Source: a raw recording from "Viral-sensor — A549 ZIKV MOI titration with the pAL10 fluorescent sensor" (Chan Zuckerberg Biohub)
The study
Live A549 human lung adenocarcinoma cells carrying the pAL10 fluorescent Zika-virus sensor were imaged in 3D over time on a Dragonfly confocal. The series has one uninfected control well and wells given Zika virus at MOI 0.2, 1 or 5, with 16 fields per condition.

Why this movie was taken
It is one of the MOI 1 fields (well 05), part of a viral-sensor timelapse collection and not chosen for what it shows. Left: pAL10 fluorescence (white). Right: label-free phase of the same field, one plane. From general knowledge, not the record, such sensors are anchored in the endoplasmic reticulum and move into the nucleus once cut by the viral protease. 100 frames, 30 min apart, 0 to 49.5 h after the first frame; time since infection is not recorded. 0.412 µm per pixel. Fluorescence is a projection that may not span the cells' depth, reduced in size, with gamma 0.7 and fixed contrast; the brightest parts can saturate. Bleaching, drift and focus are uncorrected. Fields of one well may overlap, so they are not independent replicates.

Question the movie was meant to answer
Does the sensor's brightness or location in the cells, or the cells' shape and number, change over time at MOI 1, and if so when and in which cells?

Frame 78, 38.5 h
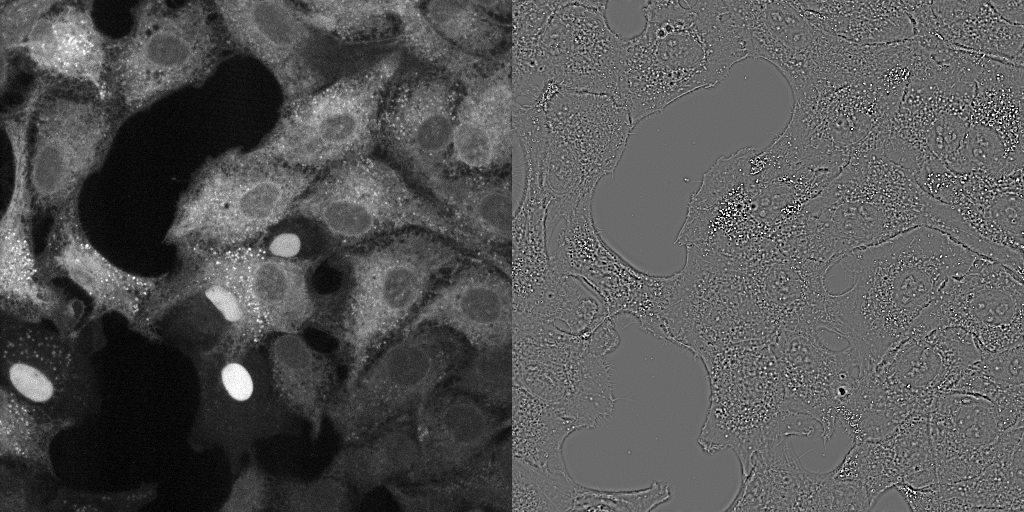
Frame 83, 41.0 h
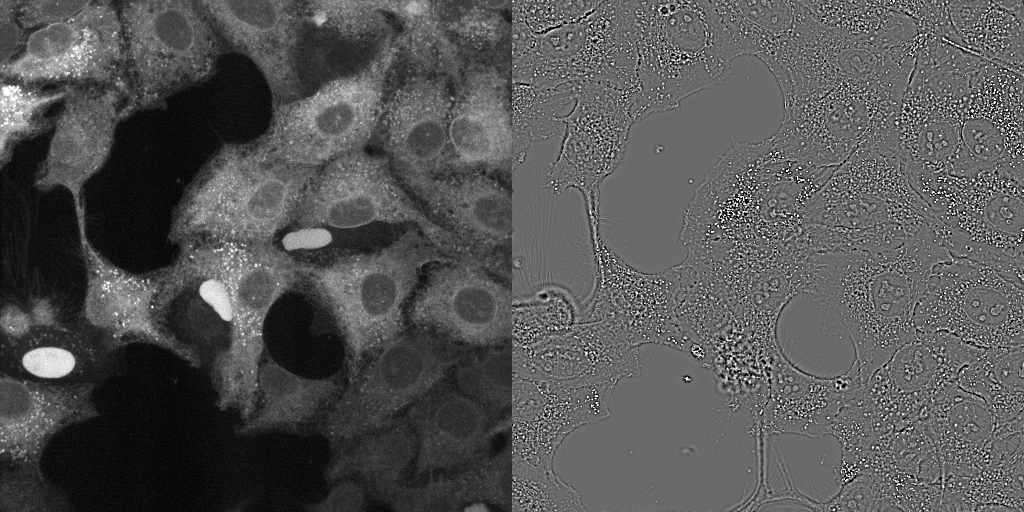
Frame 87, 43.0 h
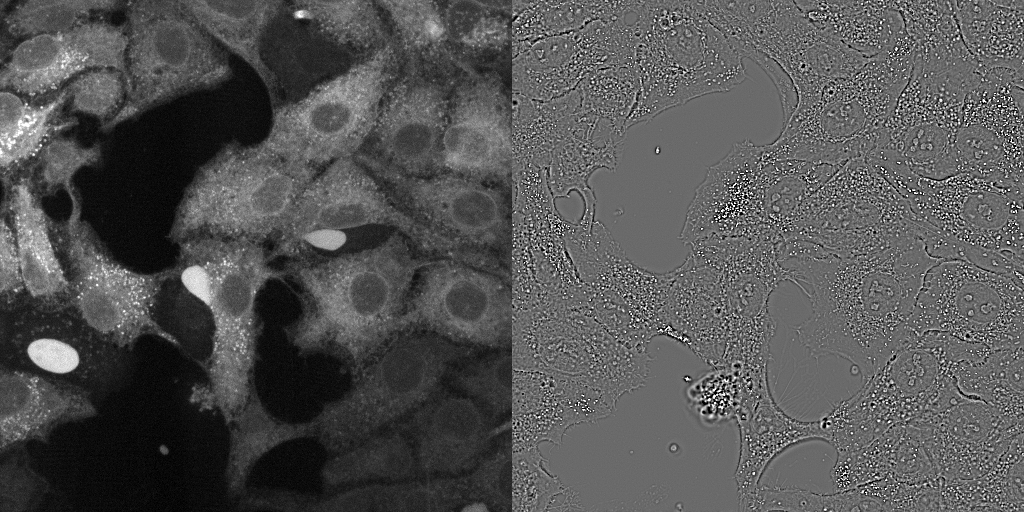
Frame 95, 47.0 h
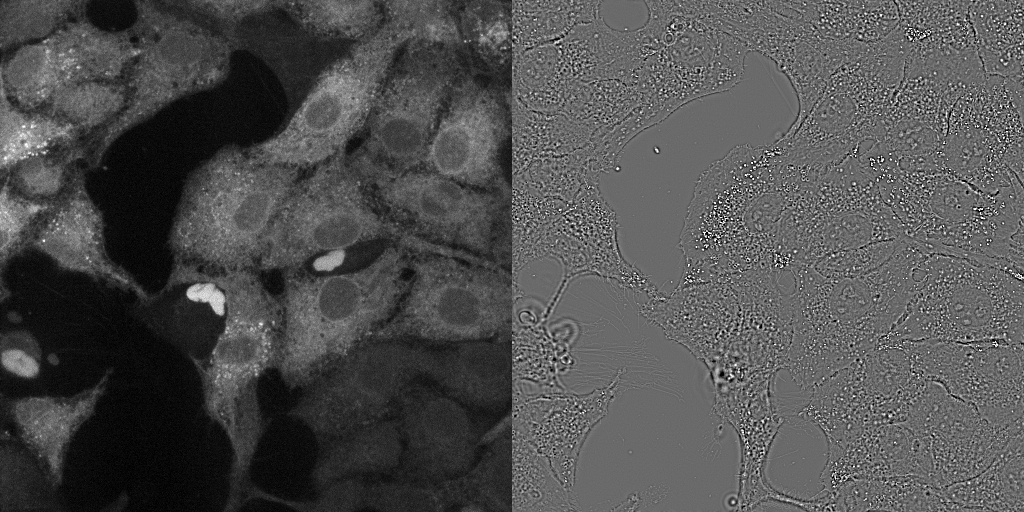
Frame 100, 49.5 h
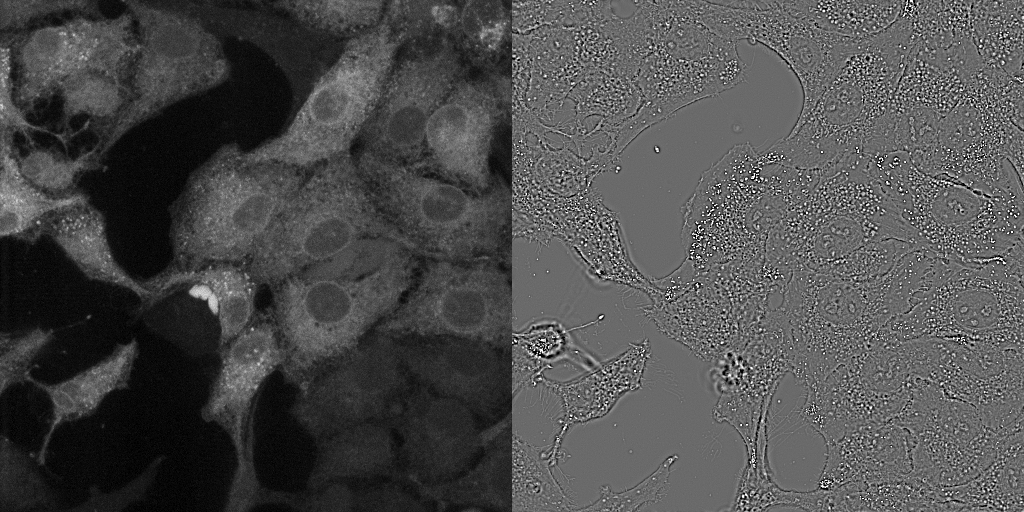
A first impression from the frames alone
Nuclear fragment spills into the cytoplasm of a flat, still-labelled cell that does not collapse for at least 2 h. Frames: the nucleus is bright and lobed at 47 h. At 47.5-48 h the signal evens out over the whole cell, with only a faint nuclear excess. The cell stays spread and fluorescent to 49.5 h, with a thin dark slit along its middle. Inference: the nuclear envelope lost its barrier (rupture or failed nuclear pores) while the plasma membrane still held the fragment. This separates two steps that ran together in the two collapsing cells. Mitosis is unlikely without rounding or daughters. The slit may be a membrane compartment that excludes the fragment, or a chromatin edge.

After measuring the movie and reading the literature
One cell's nucleus leaks without prompt collapse
In one cell of a Zika-exposed culture, the fluorescent protein packed in a crumpling nucleus spread through the whole cell within 30 minutes, and the cell stayed flat and fluorescent for the 2 hours left in the movie.

What could not be tested comes first. There is no envelope, DNA, dye or caspase marker and no raw stack, so the cause of the leak, the state of the outer membrane and the role of Zika are inferences. The event is one cell in one movie.

That cell had cut sensor, seen as a bright nucleus, and lay flat between two uncut neighbours. It was born at about 36 h. Its nucleus crumpled and its outline shrank from 123 um2 at frame 91 to 71 um2 at frame 95. Between 47.0 and 47.5 h nuclear mean fell from 464 to 216, cytoplasm rose from 54 to 172, and the ratio went from 8.6 to 1.26. It stayed at 1.21-1.25 to the last frame, 49.5 h. Phase shows a flat outline without rounding or blebs. The slit is misplaced: it lies on the border with the lower neighbour.

The cell sum is only roughly kept. It fell 15% just before, then rose 12% and 24%, with hand-drawn outlines and a field 10% brighter at frame 96. The projection may miss part of the cell and may add neighbour signal. A nucleus leaving the projected range would explain a dimmer nucleus but not a tripled cytoplasm; both would need a neighbour to slide in at that moment. The texture test against this is weak, but the old borders persist.

Mitosis looks the same for a frame or two. In 4 of 4 divisions of cut cells the signal evened out as fast. Bright daughters returned after about 1.5-2.5 h, so their absence here is not decisive. Lack of rounding for 2 h, birth 11.5 h earlier and a shrinking nucleus argue against it, leaving about 10%.

The best reading, about 75%, is that the nucleus lost its barrier and the cell did not promptly collapse. That this separates two steps is only partly supported. The edge cell also leaked while spread, then rounded within half an hour. The left cell retracted while its nucleus was still brighter. The sister, also lobed, had not leaked by the end. So 1 of 4 cut cells followed in this movie had a lasting leak, and 0 of 6 nuclear losses in three other infected movies did. The control has no cut nuclei.

The nearest paper opened, PMC5850402, follows A549 cells from sensor translocation to death. Early nuclear leakiness in apoptosis and nucleoporin changes in Zika infection are also known. What is left as new is one live example of a 2-h leak in a flat cell: a new case of a known kind.

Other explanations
1. Mitotic envelope breakdown, about 10%. For: in 4 of 4 divisions of cut cells examined (main 69-73; other2 66-73; other4 82-86 and 92-96) the signal evens out as abruptly (main 69-70: 607/113 to 177/176), and cells can still be spread in the first dispersed frames. Bright daughters reappear only after about 1.5-2.5 h, so their absence here for 2 h does not exclude it. Against: those cells contract or round within about 0.5-1 h by eye, and this one does not in 2 h; it was born only about 11.5 h earlier (frames 72-74); its nucleus was shrinking. A stalled division is not excluded.
2. Import or energy failure with intact envelope and a small fragment leaving through pores, about 10%. Fragment size is not given.
3. A neighbour sliding over, with the nucleus leaving the projection, about 3%. For: filled level (172) is near neighbour cytoplasm (214-228) and totals rose after the event. Against: old borders persist and two coincident changes are needed. The texture test is weak: CV 0.04-0.092 against 0.089-0.13, nearly equal to the lower neighbour in frames 96 and 98.
4. Lysis, under 2%: signal is retained.
5. Focus, bleaching, saturation or processing alone, under 2%: these do not triple the cytoplasm while halving the nucleus of one cell.

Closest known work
Nearest opened: PMC5850402 (passages opened): A549 cells with a Zika NS4B-NS5-NLS-GFP reporter, imaged every 10 min; over half die within 16 h of nuclear translocation, death scored by DIC shape. Same cell line and sensor logic. It says nuclear signal may weaken through lower expression or stability; the passages read do not describe release into a still-flat cell. Its movies were not seen and may contain the event.
PMC7184752 (review, passages opened): nuclear envelope leakiness early in apoptosis, caspase-dependent or not, sometimes before caspase activation. Same kind of event; not Zika.
PMC7354628 (passages opened): Zika alters TPR, Nup153 and Nup98, and NS2B3 is implicated in nucleoporin cleavage; distended envelopes by EM. A possible mechanism, fixed Huh-7 cells and blots, no live leak.
PMC8657697 (title and opening only): adenovirus destabilises the nuclear envelope and its permeability.
PMC8657813, PMC11123513 (titles and openings only): interphase rupture and repair.
LEFT AS NEW: one live example, with a cut Zika sensor, of leakage lasting 2 h in a flat cell.

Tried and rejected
Median of a supposedly empty box as background: it held cells and gave negative signals; replaced by the 1st percentile of the smoothed frame.
Automatic tracking: recovered the target, mitoses and collapses, but most track endings were bright ER patches, so fates were judged by eye and dim or short-lived leaks could be missed. The 6 non-mitotic losses: other2 at (411,324), (87,261), (117,288), (327,63), (424,123) and other9 at (397,301). Two showed some signal outside the nucleus near the loss: (117,288) had a raised cytoplasm up to frame 77, after its division, and (424,123) spread signal in frame 98 only. Another, other2 (358,91), was unclear and not counted.
Sister-nucleus areas by threshold merged with neighbours in most frames and are not used.
That the two collapsing cells lost both barriers at once: only partly true. The edge cell was leaking while spread at frame 81 (nucleus 904 to 552, though 30% of pixels were saturated at frame 80, so the fall is underestimated; cytoplasm 60 to 171) and rounded by frame 82. The left cell at frame 95 was retracted and blebbing with its nucleus still brighter.

